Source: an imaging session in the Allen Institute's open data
# One familiar picture in eight leaves the VIP cells of visual cortex active

Familiar pictures are known to suppress the VIP interneurons of mouse visual cortex. In this mouse, most of eight well-learned pictures did just that, and one did not. When that picture began to repeat, activity typically climbed over three flashes and stayed up until another picture replaced it. Of 69 cells, spread over two visual areas and five imaging planes, 59 were most active under this same picture. The mouse could be motionless, with a narrow pupil and no further interest in its task, and the cells still rose together.

That observation suggests a way to read the whole session. These cells behaved as if they were always ready to fire, with visual input acting as a brake whose strength depends on the picture and which grips quickly but takes seconds to let go. An omitted flash eased the brake briefly, a blank screen eased it for minutes, and bouts of walking and strong arousal pushed through it. The brake is an interpretation, since no inhibitory input was recorded. The measurements behind it follow.

## The cells and the experiment

VIP cells are inhibitory neurons, named for the vasoactive intestinal peptide they make, and are most common in the upper cortical layers. Other work has shown that they inhibit somatostatin cells, which in turn inhibit pyramidal neurons. Active VIP cells can therefore free pyramidal neurons from inhibition. Somatostatin cells also inhibit VIP cells, so the two compete. High-contrast gratings drive somatostatin cells and suppress many VIP cells, while faint gratings can excite VIP cells (Millman and colleagues, 2020, eLife).

Here the Allen Institute imaged VIP cells carrying the calcium indicator GCaMP6f in a six-month-old male mouse, about 11 times a second. In primary visual cortex (V1), 20 cells lay 81 µm below the surface, 15 at 152 µm and 18 at 225 µm. In the neighbouring lateromedial area (LM), 11 lay at 219 µm and five at 294 µm. Activity is given as the percentage by which fluorescence exceeded its resting level during the task, averaged over cells unless stated otherwise.

For an hour, a natural picture flashed for 250 ms every 750 ms, with grey in between. One picture repeated in a series until another took over, and a lick at the change earned water. On 181 occasions a flash was omitted. Five minutes of grey screen came before and after the task, and a film ended the session. The mouse had met these pictures in 52 earlier sessions, and omissions in ten.

Two habits made this animal informative. It hardly ran, exceeding 5 cm/s for only 1.3% of the task, so locomotion rarely masked what vision did to the cells. It also gave up abruptly. For 43 minutes it caught 64 of 75 changes, along with many premature licks. It then ignored all of the remaining 102. The same cells thus saw the same pictures in a working and an idle animal.

## 1. Each picture sets a level that two areas share

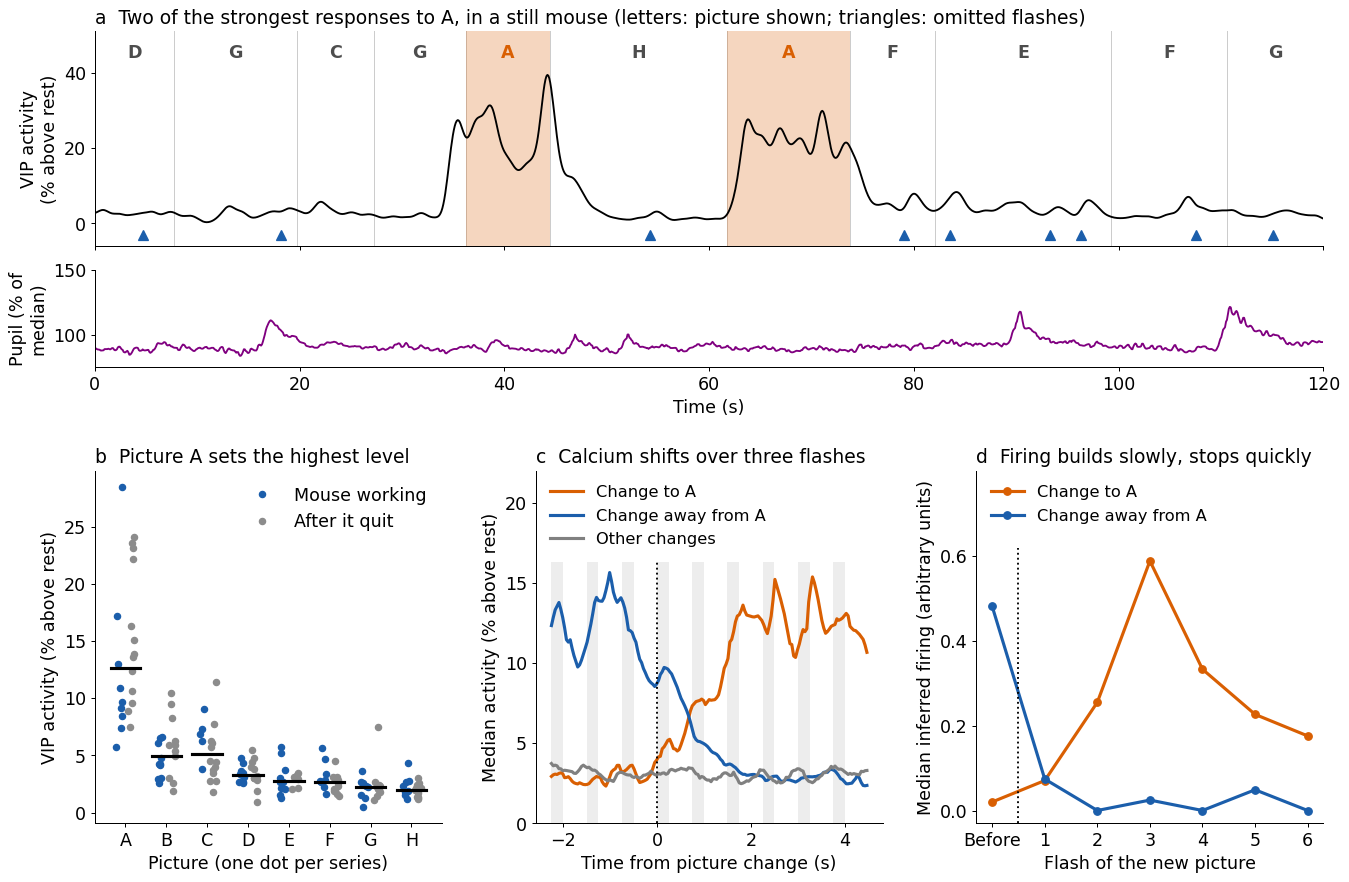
The pictures are lettered here from A to H, roughly in order of the activity they allowed. With the mouse still and its pupil undilated, the population sat at a median of 12.7% above rest under picture A. It sat at about 5% under B and C, and between 2.0% and 3.3% under the other five. Across 156 series of repeats, these differences far exceeded any produced by 2,000 shuffles of the picture labels. The other seven pictures also differed reliably among themselves.

The cells largely agreed with one another. Picture A was the best picture for 46 of 53 cells in V1 and 13 of 16 in LM, and the two areas ranked the eight pictures almost identically (rank correlation 0.88). The preference survived the loss of motivation: A came first for 49 cells while the mouse worked and for 56 after it quit. Pupil size, gaze, eye opening and brain position did not differ detectably between pictures in these quiet periods. Subtracting all of the glow from the surrounding tissue left the effect intact.

Picture A also accounted for most of the bursts that would otherwise look spontaneous. The population surged past 20% above rest 50 times during the task. Twenty-five surges came with walking or a dilated pupil, and 12 more followed omissions. Of the remaining 13, eleven peaked under A, which made up only 13% of the sequence. The link was not absolute, and the first surge in the figure starts just before A appears.

The likeliest mechanism is that A is poor at recruiting the inhibition that other pictures recruit. Fifty-two cells dipped just after the flash of at least one picture. Only a handful rose just after any flash, mostly that of A. Under A the population roughly matched its level on the opening grey screen and stayed below its level on the closing one. Picture A may simply offer little contrast in the part of the visual field that these cells serve. That is a guess, because the pictures could not be inspected, and the few excited cells suggest some direct drive as well.

## 2. Activity builds with repetition but stops quickly

Sensory responses usually peak at a new stimulus and then adapt. These cells did the reverse. Across 17 changes to picture A with no omission nearby, median activity went from 2.6% before the change to 5.0%, 8.6% and 12.8% over the first three flashes. The third flash exceeded the first in 14 of the 17. Activity then held at 12 to 14% for another dozen flashes, and near 10% in the few much longer series.

The calcium indicator smears activity in time and must contribute to this slow rise, but it probably does not explain all of it. Firing inferred from the calcium signal also grew from the first flash of A to the third.

The way down was faster than it looked. When another picture replaced A, fluorescence fell from 10.5% to 8.9%, 4.8% and 3.1% over three flashes. Inferred firing, however, dropped by two thirds or more at the first flash and had all but stopped by the second, so much of that tail is probably calcium fading in cells already quiet.

Competition between VIP and somatostatin cells could produce this asymmetry. Each small gain by the VIP cells would weaken their rivals and permit a further gain, until a picture that drives the rivals strongly ends the climb at once. This session cannot test that idea.

## 3. A blank screen releases the cells for minutes

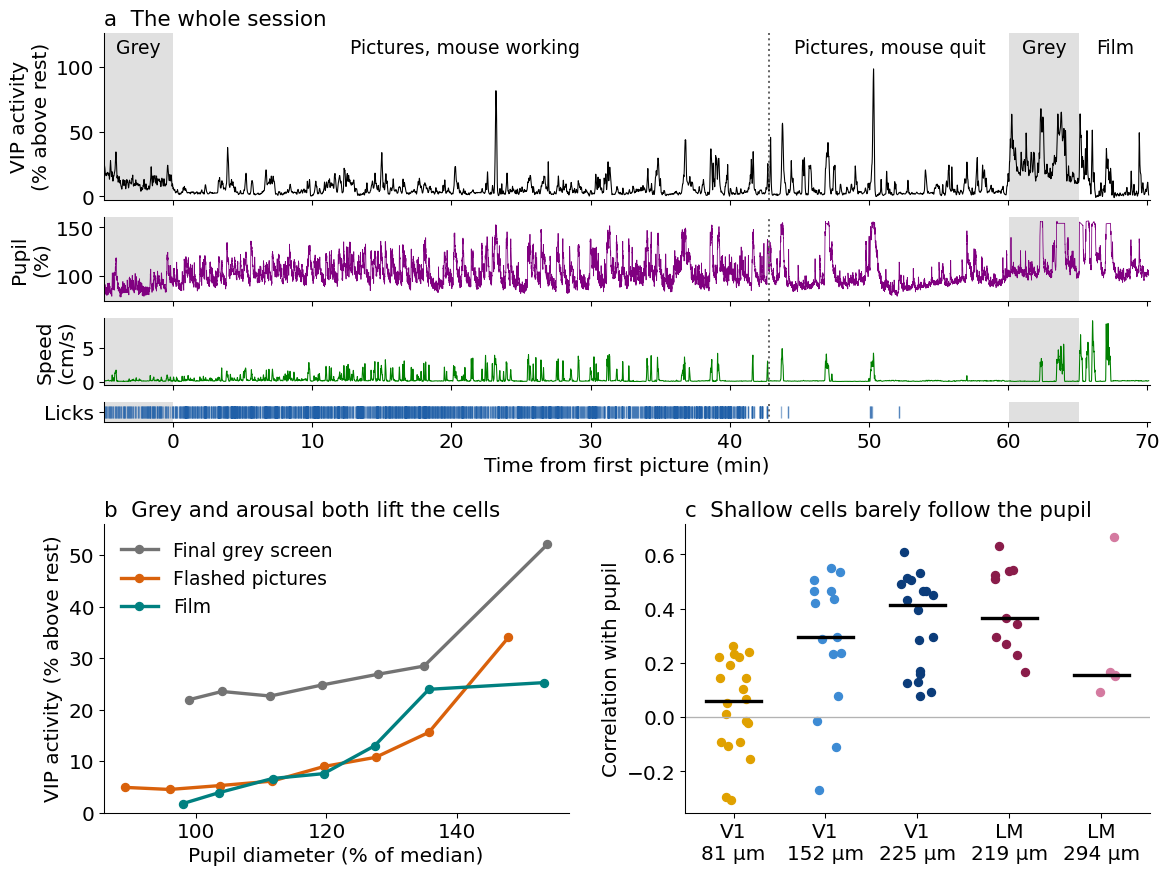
The onset of the task turned the VIP population down. Activity fell from 11.6% in the last two minutes of the opening grey screen to 3.3% in the first two minutes of pictures, and 64 of 69 cells declined. The end of the task did the opposite. Activity rose from 6.7% in the last two minutes of pictures to 27% in the first two minutes of grey, and 67 cells increased. The wheel was still throughout those four minutes. No two-minute stretch of the task had averaged more than about 11%.

Arousal does not explain the release. With the mouse still and pupil size matched, the cells sat at 6.5% under flashed pictures, 23% under the closing grey screen and 3.4% under the film. The film matters because it came last and had no rhythm of flashes and no rewards. It shows that the high level on grey was not a drift in the recording, and that the suppression does not need the task.

Apart from two surges during walking, the release was strongest early, averaging 39% in the first half minute of grey and 13% in the last. The closing grey screen also allowed about twice the activity of the opening one. An hour of suppression may leave a rebound, although activity also started high and sank on the opening screen, and the mouse's state differed between the two periods.

## 4. Walking and arousal lift the cells at middle depth more than the shallowest

Arousal had a steeply curved relation to activity. During the task the population stayed near 5% when the pupil was below its median diameter, and modest dilation added little. In the 90 seconds when the pupil was more than 40% wider than its median, at times too wide to track, activity averaged 34%. The mouse was walking for most of that time, so movement and arousal cannot be separated here. In the two largest episodes the population's mean fluorescence roughly doubled, with the pictures still flashing.

The cells did not share this drive equally. In V1, the median correlation between a cell and the pupil was 0.06 at 81 µm, 0.30 at 152 µm and 0.41 at 225 µm. Much of it came from the bouts of movement: with the mouse still, the order held but the values fell to −0.07, 0.02 and 0.15. The shallow cells were not just noisier. Among cells with the clearest signals the contrast was 0.12 against 0.47, and it survived correction for brain movement. For most shallow cells the screen mattered more: 13 of 20 were lifted further by the closing grey than by a wide pupil, against 2 of 18 at 225 µm.

LM cells at 219 µm resembled their V1 counterparts, with an overall correlation of 0.37. The five deepest LM cells reached only 0.16, so the coupling does not simply grow with depth.

Acetylcholine from the basal forebrain is known to recruit VIP cells through nicotinic receptors, chiefly when cortex is strongly activated (Alitto and Dan, 2013, Frontiers in Systems Neuroscience). That would fit the steep curve. A different VIP subtype near the border of layer 1, with less of this input, is one guess for the depth difference.

## 5. When a flash is omitted, cells at middle depth climb first

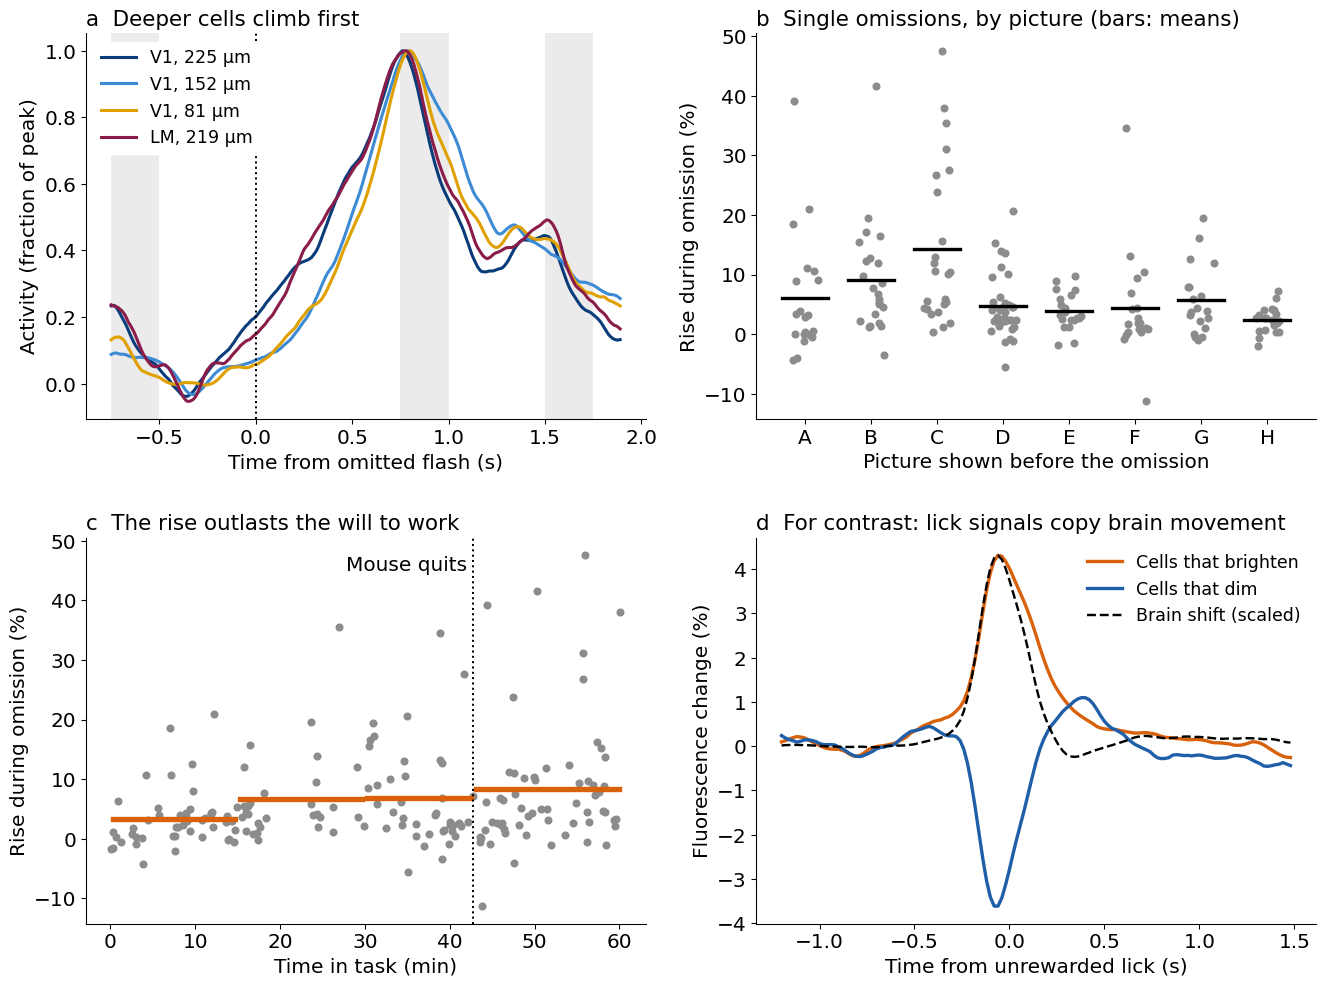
VIP cells are known to ramp up between familiar pictures and to ramp further when one is omitted (Garrett and colleagues, 2020, eLife). Here 66 of 69 cells rose during omissions, by 6.4 percentage points on average. They kept climbing until the next picture arrived, peaking 0.78 seconds after the missing flash was due. The rise was as large when the mouse neither moved nor licked.

The climb had an order. V1 cells at 225 µm reached half their peak 0.37 seconds after the omitted flash, cells at 152 µm at 0.48 seconds, and cells at 81 µm at 0.51 seconds. The lag across V1 was 140 ms, with a 95% interval of 30 to 330 ms allowing for variation among both cells and omissions. LM cells at 219 µm, at 0.34 seconds, matched V1 cells at the same depth, but the five at 294 µm were no earlier, at 0.41 seconds. The order of individual cells was only moderately repeatable, correlating at about 0.5 between alternate omissions.

The early cells were already rising before the flash was due. In ordinary half-second gaps, cells near 220 µm swung by about 1.7 points, while the two shallower groups swung by only 0.6. The deeper cells thus follow even ordinary gaps, and the shallower ones mainly report gaps that last too long.

This needs no detector of surprise. Cells recovering from suppression at different speeds would behave in the same way, and the slower ones would look selective for omissions. Electrical recordings in this task likewise show visual cortical neurons ramping straight through the time of the missing flash (Nitzan and Buzsáki, 2025, Science Advances). The fixed rhythm cannot rule out a learned expectation, however.

## 6. The omission signal outlasts motivation and may depend on the picture

If the omission rise served the mouse's readiness to respond, it should have faded when the mouse quit. It did not. It averaged 3.3 points in the first quarter hour, 6.6 in the second, 6.9 in the remaining working minutes and 8.3 after quitting. The upward trend is only weakly supported (p = 0.04), and the early step largely reflects which pictures happened to be showing. While the mouse worked, the size of the rise did not predict whether it licked at the next picture.

Single omissions were very unequal. The median rise was 3.8 points, and the largest tenth of omissions supplied 43% of the summed response. V1 and LM had their large and small responses together, with a correlation of 0.65.

Some of this variation followed the picture. The rise averaged 14.3 points after picture C and 9.1 after B, but only 2.4 after H, the most suppressive picture. This is tentative (p = 0.025). It was clear only after the mouse quit, and hardly any cell showed it convincingly on its own. Picture A, already at a high level, gave an ordinary rise of 6.1 points.

Work on the larger Allen dataset describes the VIP omission signal as carrying no information about the missing picture (Najafi and colleagues, 2025, iScience). The effect here need not imply a prediction of that picture. Most cells favoured the same one or two pictures, as expected if some pictures merely leave less suppression behind them.

## 7. The cells report the scene and the state, but hardly the change or the reward

A few cells were enough to convey the broad conditions. Tested on series not used for training, five randomly chosen cells distinguished a flash of A from the other pictures with a score of 0.85, where 0.5 is chance and 1 is perfect. All 69 reached 0.93. For omissions, five cells scored 0.74 and all cells 0.89. Five cells predicted 30% of the variance in pupil size, and all cells 64%, or 34% when the mouse was still.

Naming the exact picture was harder. One cell identified it on 19% of single flashes, ten cells on 28% and all cells on 43%, against a chance level of 12.5%. The population average alone achieved 28%, so differences among cells do add information to the shared signal.

The events that mattered to the mouse left little trace. The 113 changes that it missed produced no population transient beyond that of a repeated flash. After it quit, all cells together told a change from a repeat with a score of just 0.58.

Detected changes did come with a sharp transient, but this was largely mechanical. Each bout of licking shifted the brain by about 5 µm. At unrewarded licks 37 cells brightened and 18 dimmed, closely following the time course of that shift, and rewarded licks produced nearly the same pattern across cells. The cells told detected changes from premature licks with a score above 0.7, but brain movement alone scored above 0.9. A small real response could be hidden underneath.

Once the shift had passed, from 0.5 to 2 seconds after a rewarded lick, population activity had changed by 0.0 ± 0.6 points, even though the pupil widened by about 12%. A later rise was absent when the mouse stayed still. Reward activates most VIP cells across the cortex of mice that are first learning an auditory task (Szadai and colleagues, 2022, eLife). Long training, or the continuing flashes, may explain its absence here.

## What this suggests about the circuit

In this one mouse, VIP cells in two visual areas carried a slow, largely shared signal. It was low under most pictures and the film, and high under one picture, in long gaps, on a blank screen and during aroused walking. Given their known wiring, such cells would relieve pyramidal neurons of inhibition when visual drive is weak or the animal is aroused, and restore that inhibition when drive is strong.

Neither somatostatin nor pyramidal cells were recorded, and each depth was sampled by a single field of view. The reading does make a prediction that can be tested. Somatostatin cells in the same patch of cortex should rank these eight pictures in roughly the opposite order, with picture A last.

